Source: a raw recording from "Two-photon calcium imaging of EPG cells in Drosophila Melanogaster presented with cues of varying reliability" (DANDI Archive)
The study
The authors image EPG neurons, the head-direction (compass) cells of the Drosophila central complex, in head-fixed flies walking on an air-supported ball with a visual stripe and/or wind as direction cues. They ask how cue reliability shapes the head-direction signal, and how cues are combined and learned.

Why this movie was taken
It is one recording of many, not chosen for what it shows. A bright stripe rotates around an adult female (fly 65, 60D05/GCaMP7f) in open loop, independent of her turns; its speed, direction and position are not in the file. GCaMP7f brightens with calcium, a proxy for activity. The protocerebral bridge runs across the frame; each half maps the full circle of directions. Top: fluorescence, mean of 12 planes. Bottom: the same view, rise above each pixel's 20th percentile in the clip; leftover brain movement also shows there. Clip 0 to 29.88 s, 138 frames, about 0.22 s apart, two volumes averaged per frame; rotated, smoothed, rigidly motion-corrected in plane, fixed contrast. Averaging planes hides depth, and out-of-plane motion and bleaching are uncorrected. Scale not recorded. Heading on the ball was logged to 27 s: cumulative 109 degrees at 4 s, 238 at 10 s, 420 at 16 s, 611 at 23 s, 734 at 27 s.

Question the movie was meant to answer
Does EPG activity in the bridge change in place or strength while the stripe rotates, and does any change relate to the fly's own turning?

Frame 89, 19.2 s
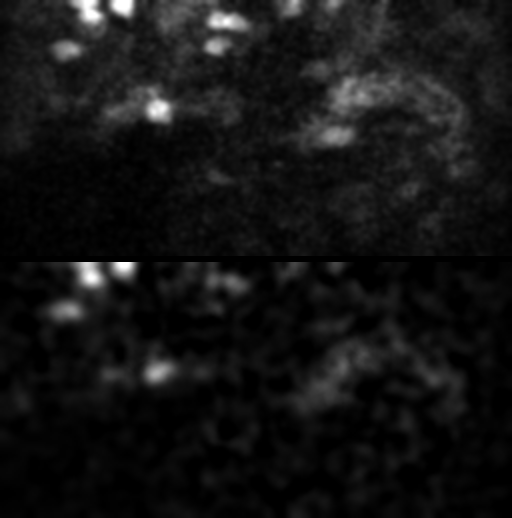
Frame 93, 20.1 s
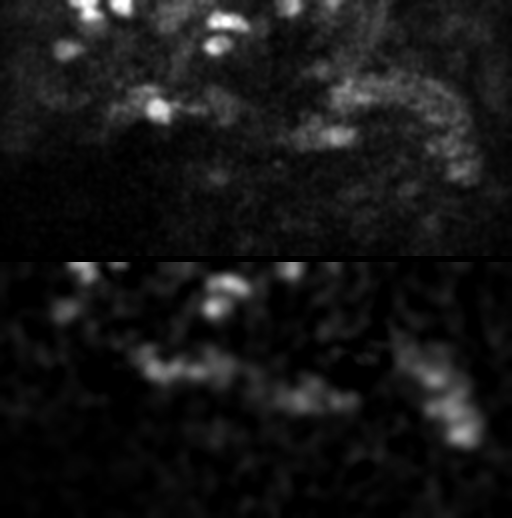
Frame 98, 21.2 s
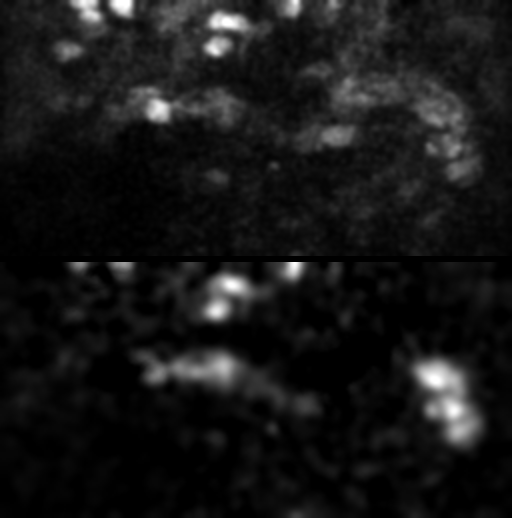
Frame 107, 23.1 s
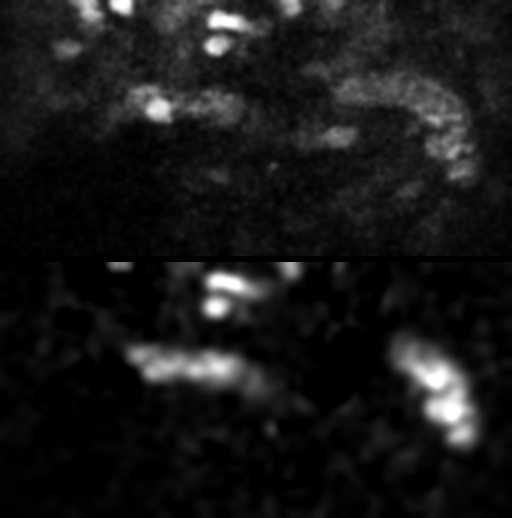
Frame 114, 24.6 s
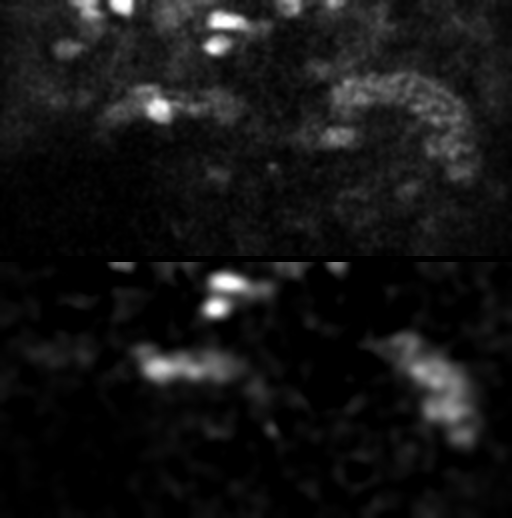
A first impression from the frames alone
The bump goes from almost no net progress to about one full circuit of the map. In the frames, the bump wavers between the medial arch and the innermost glomerulus until about 18 s. From 19.2 s it passes the innermost glomerulus, appears at the lateral end (20.1 s), sits laterally, moves over the shoulder (25.5 s) and is back in the medial arch by 28.4 to 29.4 s. That is one direction throughout and roughly 360 degrees. By the log she turned about 521 degrees in the first 19 s with little net bump movement, then about 213 degrees from 19 to 27 s during most of this circuit. A fixed turning gain fits neither epoch. Inference: the bump was held by a visual or learned anchor, or by uneven ring connections, and escaped when it weakened; otherwise it began to follow a slow cue. The medial arch, occupied early, at 16 to 17 s and at the end, may be a preferred state.

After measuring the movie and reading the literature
Compass signal wavers, then laps the map once
In one recording of one fly, the compass signal made almost no net progress for 18 seconds although she kept turning, then shifted about half the map in one second, stayed there for several seconds and came back to where it began, so that it completed roughly one lap for reasons not shown.

What cannot be tested comes first. The stripe's position, the separate imaging planes and the fly's remaining trials are not available, so the cause of this event stays open.

In one trial of one fly, the bump of compass activity ended the first 19 s about where it was at 1 s (+21 deg) while she turned 446 deg. It then moved about -260 deg by 27 s for 213 deg of turning, and about one lap by 29.9 s. These numbers hold in 12 of 12 versions of the region and baseline. The first reader's contrast is real.

The shape needs correcting. Before the lap the bump drifted outward to the shoulder. About half the lap then fell in one second, followed by a hold of several seconds and a return. At 19.6 s activity was mostly innermost, then appeared laterally. The tip led most lateral bins by one frame, but one shoulder bin rose with it, so a jump is possible.

Could processing make it? Shift, repeats and background are clean, and a second baseline agrees. All measures share the same 12-plane mean and two-volume average, which hide depth and blur a fast step; the 20th-percentile baseline dims places lit for most of the clip; and the excerpt holds a single lap.

A late switch to a slow cue is unlikely: the bump moved about 40 deg while the slowest listed stripe would move about 140, if that list applies. "No fixed turning gain" is fair for net motion. Turn-by-turn gain is not settled: the early slope of -0.69 reverses with clock offsets of half to one second, and the late slope rests on one second. Low bump strength at 19-20 s fits the idea of escape, but a similar dip at 26.6 s brought none, and low total signal was common earlier.

Other movies make it less special. In flies 68 and 64 the bump either returns or gains about a lap in each cycle of a 0.525 Hz rhythm, presumably the stripe; near-laps are 4 of 15 and 7 of 15 cycles, with the two halves often disagreeing on which. The sister trial of fly 65 also holds, shifts by half the map with almost no turning and holds again, but its bump fades, so direction is undefined. That trial carries a weak stripe-like rhythm (p 0.035); the main one does not (p 0.225), though a rhythm of 10% of the variance would be missed 4 times in 10.

I favour a poorly anchored bump that slipped once (about 50%), with partial stripe drive next (25%). Drift and large bump shifts are known from darkness and from P-EN block (PMC5440168). What remains new is one example under a rotating stripe. The source text read does not report it; Extended Data Fig. 7 could not be seen.

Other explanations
1. Partial stripe drive, about 25% (raised after). For: the sister trial of this fly has a weak rhythm at 90/180 deg/s equivalents (p 0.01 and 0.005; p 0.035 for the best of five). Flies 64, 66 and 68 are strongly rhythmic (explained fraction 0.87, 0.72, 0.66). Against: none detected in the main trial (p 0.225 for the best of five). An injected rhythm at 10% of fast variance is found 6 of 10 times and at 20% 10 of 10, so a weak drive could be missed. The 30 and 60 deg/s speeds lie below the filter and were not tested for a rhythm.

2. Late switch to following a slow cue, about 5%. The listed minimum of 30 deg/s gives about 140 deg in 20.3-25 s; the bump moved about 40. Caveat: Methods describe 60-s blocks, this file is 30 s, so the list may not apply.

3. Uneven ring or preferred state at the medial arch, about 10%. For: dwell peaks in the same bin in 2 of 2 trials of this fly (0.25, 0.31). Against: it also holds elsewhere for 6-8 s, and the arch is the brightest tissue.

4. Depth or motion artefact for the 19-20 s step, about 3%. Against: a check. Single planes could not be checked.

Separate question of form: jump rather than continuous wrap, about 35%, compatible with any of these.

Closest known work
Nearest opened: PMC5440168 (Turner-Evans 2017, keyword passages). Same: the bump tracks turns but drifts in darkness, with larger low-frequency shifts; with P-EN output blocked it can move far during small turns, which the authors speculate comes from low bump amplitude. Differs: darkness or P-EN block, not an open-loop stripe; no waver-then-lap trial in the passages read.

PMC12321575 (opened, source). Same: cue control varies between individuals. Differs: no single-trial slip described in the text read.

PMC10060160 (abstract only, not opened): mouse head-direction drift and reorientation.

PMC4704792 and PMC7688015 could not be opened; nothing is claimed from them.

Left as new: one example of the event under an open-loop stripe, without a cause.

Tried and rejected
- My first statement that fly 65 shows no stripe lock in either trial: withdrawn. With preset speeds the sister trial is weakly rhythmic; the earlier search over all frequencies had missed it.
- My first statement that 4 of 4 open-loop movies repeat the finding: withdrawn and replaced by the narrower counts.
- "Turns push the bump and something pulls it back" as shown: reduced to suggestive (lag and leave-one-out).
- Left half as independent proof of direction: lateral part missing.
- Restoring-force fit, k -0.39, R2 0.43: a noisy bounded signal gives a negative k anyway.
- Sister trial as a second lap: direction undefined at vector strength 0.07.
- Rhythms of 0.525 and 0.26 Hz equal 189 and 94 deg/s, about 5% above 180 and 90. I scaled the preset speeds by 1.047 on that guess; a time-base mismatch is not established.

